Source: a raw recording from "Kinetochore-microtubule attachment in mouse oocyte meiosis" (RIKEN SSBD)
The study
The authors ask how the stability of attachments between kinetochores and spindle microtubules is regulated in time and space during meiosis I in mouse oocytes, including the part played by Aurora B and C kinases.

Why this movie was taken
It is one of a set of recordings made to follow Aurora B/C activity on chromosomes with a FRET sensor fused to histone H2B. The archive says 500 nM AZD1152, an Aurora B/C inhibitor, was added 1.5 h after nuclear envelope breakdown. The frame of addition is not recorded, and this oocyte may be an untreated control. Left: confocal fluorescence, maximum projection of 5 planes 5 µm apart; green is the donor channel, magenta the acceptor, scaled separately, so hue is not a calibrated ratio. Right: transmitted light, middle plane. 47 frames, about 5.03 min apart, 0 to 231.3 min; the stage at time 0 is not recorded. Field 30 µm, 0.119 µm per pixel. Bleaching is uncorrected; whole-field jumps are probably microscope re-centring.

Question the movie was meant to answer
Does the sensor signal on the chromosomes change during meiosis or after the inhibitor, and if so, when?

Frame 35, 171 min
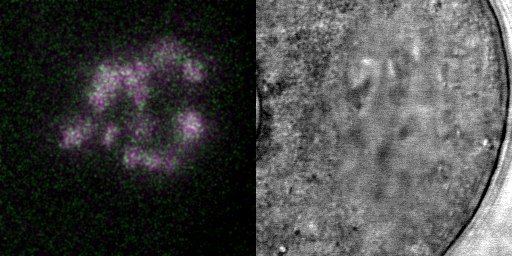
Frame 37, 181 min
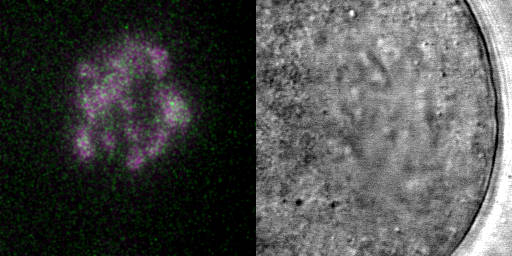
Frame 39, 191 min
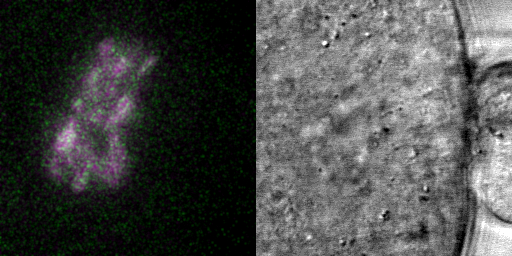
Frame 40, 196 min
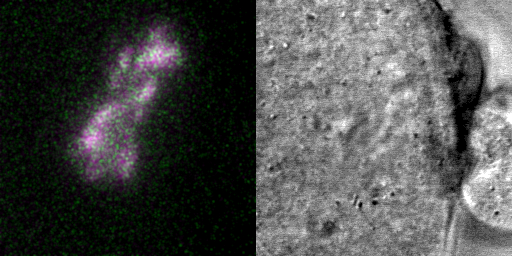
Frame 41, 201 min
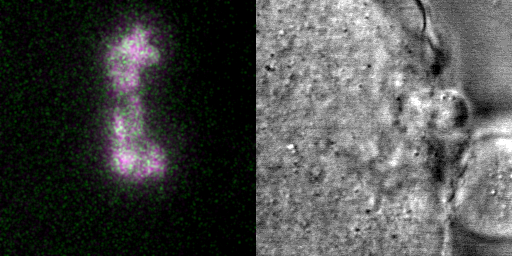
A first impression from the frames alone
Anaphase-like stretching starts without any preceding plate, at about 190 min of recording. Seen: at 181 min the chromosomes still surround an irregular chromatin-poor centre. At 191 min they are thin strands and rods, and at 196 min a stretched array about 20 µm long with strands across its waist. No sampled frame shows an aligned plate. Established: undisturbed mouse oocytes enter anaphase 7-9 h after envelope breakdown (PMC6168559), and Aurora B/C support error correction and checkpoint signalling. Inference: if recording began near envelope breakdown, this oocyte leaves meiosis I several hours early with unresolved attachments, as a checkpoint override would produce. The stage at time 0 is not documented, so the earliness is conditional.

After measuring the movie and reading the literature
Chromosomes stretch apart without a visible plate
In two of four mouse egg cells from a set recorded with an Aurora B/C-blocking drug, the chromosomes stretched as if dividing with no lined-up plate in view and then drew back into one connected mass, a defect already described for eggs lacking these kinases, although which cells received the drug is not recorded.

Missing first: treatment and envelope breakdown time are not recorded for any oocyte, there is no full z-stack, and no checkpoint or homolog marker. The cause, the earliness and the absence of a plate in three dimensions are therefore untested.

What is seen is solid. In L22 the chromosomes form an open irregular ring until about 176 min, begin to close at 181 min, and at 186 min fill a barrel 14.3 by 12.0 µm. At 191-201 min the group narrows to 5.8 µm and reaches about 17 µm, with strands across its waist. At 201 min two lobes share the signal 45:55 and the waist is at 39 % of the weaker lobe; at 211 min it is at 88 %. The group never parts. The result holds over four thresholds, and signal is conserved.

'No plate' holds only for the projected view. L7's edge-on plate is about 15.5 by 8.5 µm, so face-on it would resemble L22's disc at 181-186 min. The centre of the ring also reads bright at 136-146 min. A brief tilted plate has about 30 % probability.

Three of four oocytes stretch, at 181, 191 and about 206 min. Two of four, L22 and L23, do so with no plate seen first and end connected. L23 also extends a large protrusion that disappears. L26 differs: it has a partial plate with chromosomes off it, and ends as two parted masses split 19:81. L7 aligns and does not divide.

The best explanation is an early anaphase I attempt caused by Aurora B/C inhibition weakening error correction and the checkpoint (cause 65 %). Early timing is inferred from L7, which takes about 2.3 h from open ring to plate, and from normal anaphase at 7-9 h. That L22, L23 and L26 were treated is inferred from their behaviour, which is partly circular, and the sensor ratio is too confounded to decide. Whether homologs came apart in L22 is open, since an inhibitor study is cited for unresolved chiasmata.

This is known biology. Disrupting Aurora B/C in mouse oocytes is reported to cause misalignment, premature segregation, and polar bodies that form and retract, with the same said of AZD1152. The source paper was not available, so whether it mentions this is unknown; the record does not. What is left is a 5-min view of the shape change in two oocytes, and a caution that late sensor readings here come from compacting chromatin.

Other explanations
1. Normal timing, recording begun many hours after breakdown (20 %). For: stage unrecorded. Against: L7 begins unaligned and takes about 2.3 h to align; L22 begins scattered.
2. A brief face-on or tilted plate preceded stretching in L22 (30 %; compatible with early anaphase). For: disc of the right size at f37-38, 5 µm planes, core/rim above 1 at f28-29. Against: open irregular ring at f33-36, core/rim 0.59-0.79, only 10-25 min before stretching.
3. Spindle or chromosome collapse without homolog separation (25 %, overlaps the best explanation). For: L22 ends connected; PMC4542505 cites Aurora-inhibited oocytes that fail to activate APC/C and keep chiasmata. Against: near-equal lobes with a deep waist in L22 f41 and L23 f39, cortical protrusion.
4. Early exit for another reason, such as sensor overexpression, or oocyte variability in untreated cells (15 %). For: no treatment record; L7 need not be a control. Against: three similar events, the phenotype expected of the drug.
5. Photodamage or dying oocyte (5 %). For: blebbing and compact end state. Against: L7, same file set and recording length, stays intact.
6. Focus, projection or display alone (under 3 % for stretching). Against: signal conserved, AR robust to threshold, several frames.

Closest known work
Nearest opened: PMC3937256 (opened by passages). Dominant-negative Aurora C in mouse oocytes gives misalignment and polar bodies that start and retract, said to match ZM447439/AZD1152; it cites high ZM447439 as bypassing the checkpoint (Lane 2010, known here only from that citation and its title). Same: species, stage, misalignment, retraction. Different: mainly genetic, no H2B sensor, no 5-min chromosome shape sequence; Aurora C-specific loss delays exit.
PMC4534787 (opened by passages): review listing misalignment, premature segregation and cytokinesis failure for kinase-dead Aurora C, partly recapitulated by AZD1152.
PMC4542505 (opened by passages): review; cites unresolved chiasmata, supports rival 3.
PMC2082075 and PMC5733479 (opened by passages): losing checkpoint proteins hastens anaphase I; different target.
PMC8590096 (opened by passages): a trend for some Aurora B knockout oocytes to extrude 1-2 h early; milder.
PMC6168559 (opened by passages): normal timing only.
PMC2765619 (opened by passages): Bub3 knockdown, missegregation without early anaphase.
PMC7363986 (opened by passages): vitrified oocytes, attachment errors, no early exit.
PMC2903667 and PMC2995614 requested, not open.
Left as new: only the 5-min path from ring to lobes to merged mass, in two oocytes.

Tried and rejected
- Donor/acceptor ratio to assign treatment: rejected, confounded.
- Round body at the cortex, f39-41, as a polar body: rejected, appears after a field/focus jump.
- AR>2 alone as anaphase onset: rejected, also crossed by L7 and early L23; used only with image inspection.
- Component counts as a measure of separation: rejected, unstable with dim chromosomes.
- Automatic waist measure in L26 f42-43: rejected, it finds off-plate chromosomes rather than a division gap (split 94:6); f45-47 are clear.
- Dark centre as a constant feature of L22: rejected, f28-30 read 1.00-1.24.
- Earlier wording that the division 'fails' in all stretched oocytes: narrowed, L26 does not merge.
- Focus loss and frame duplication as causes: rejected.

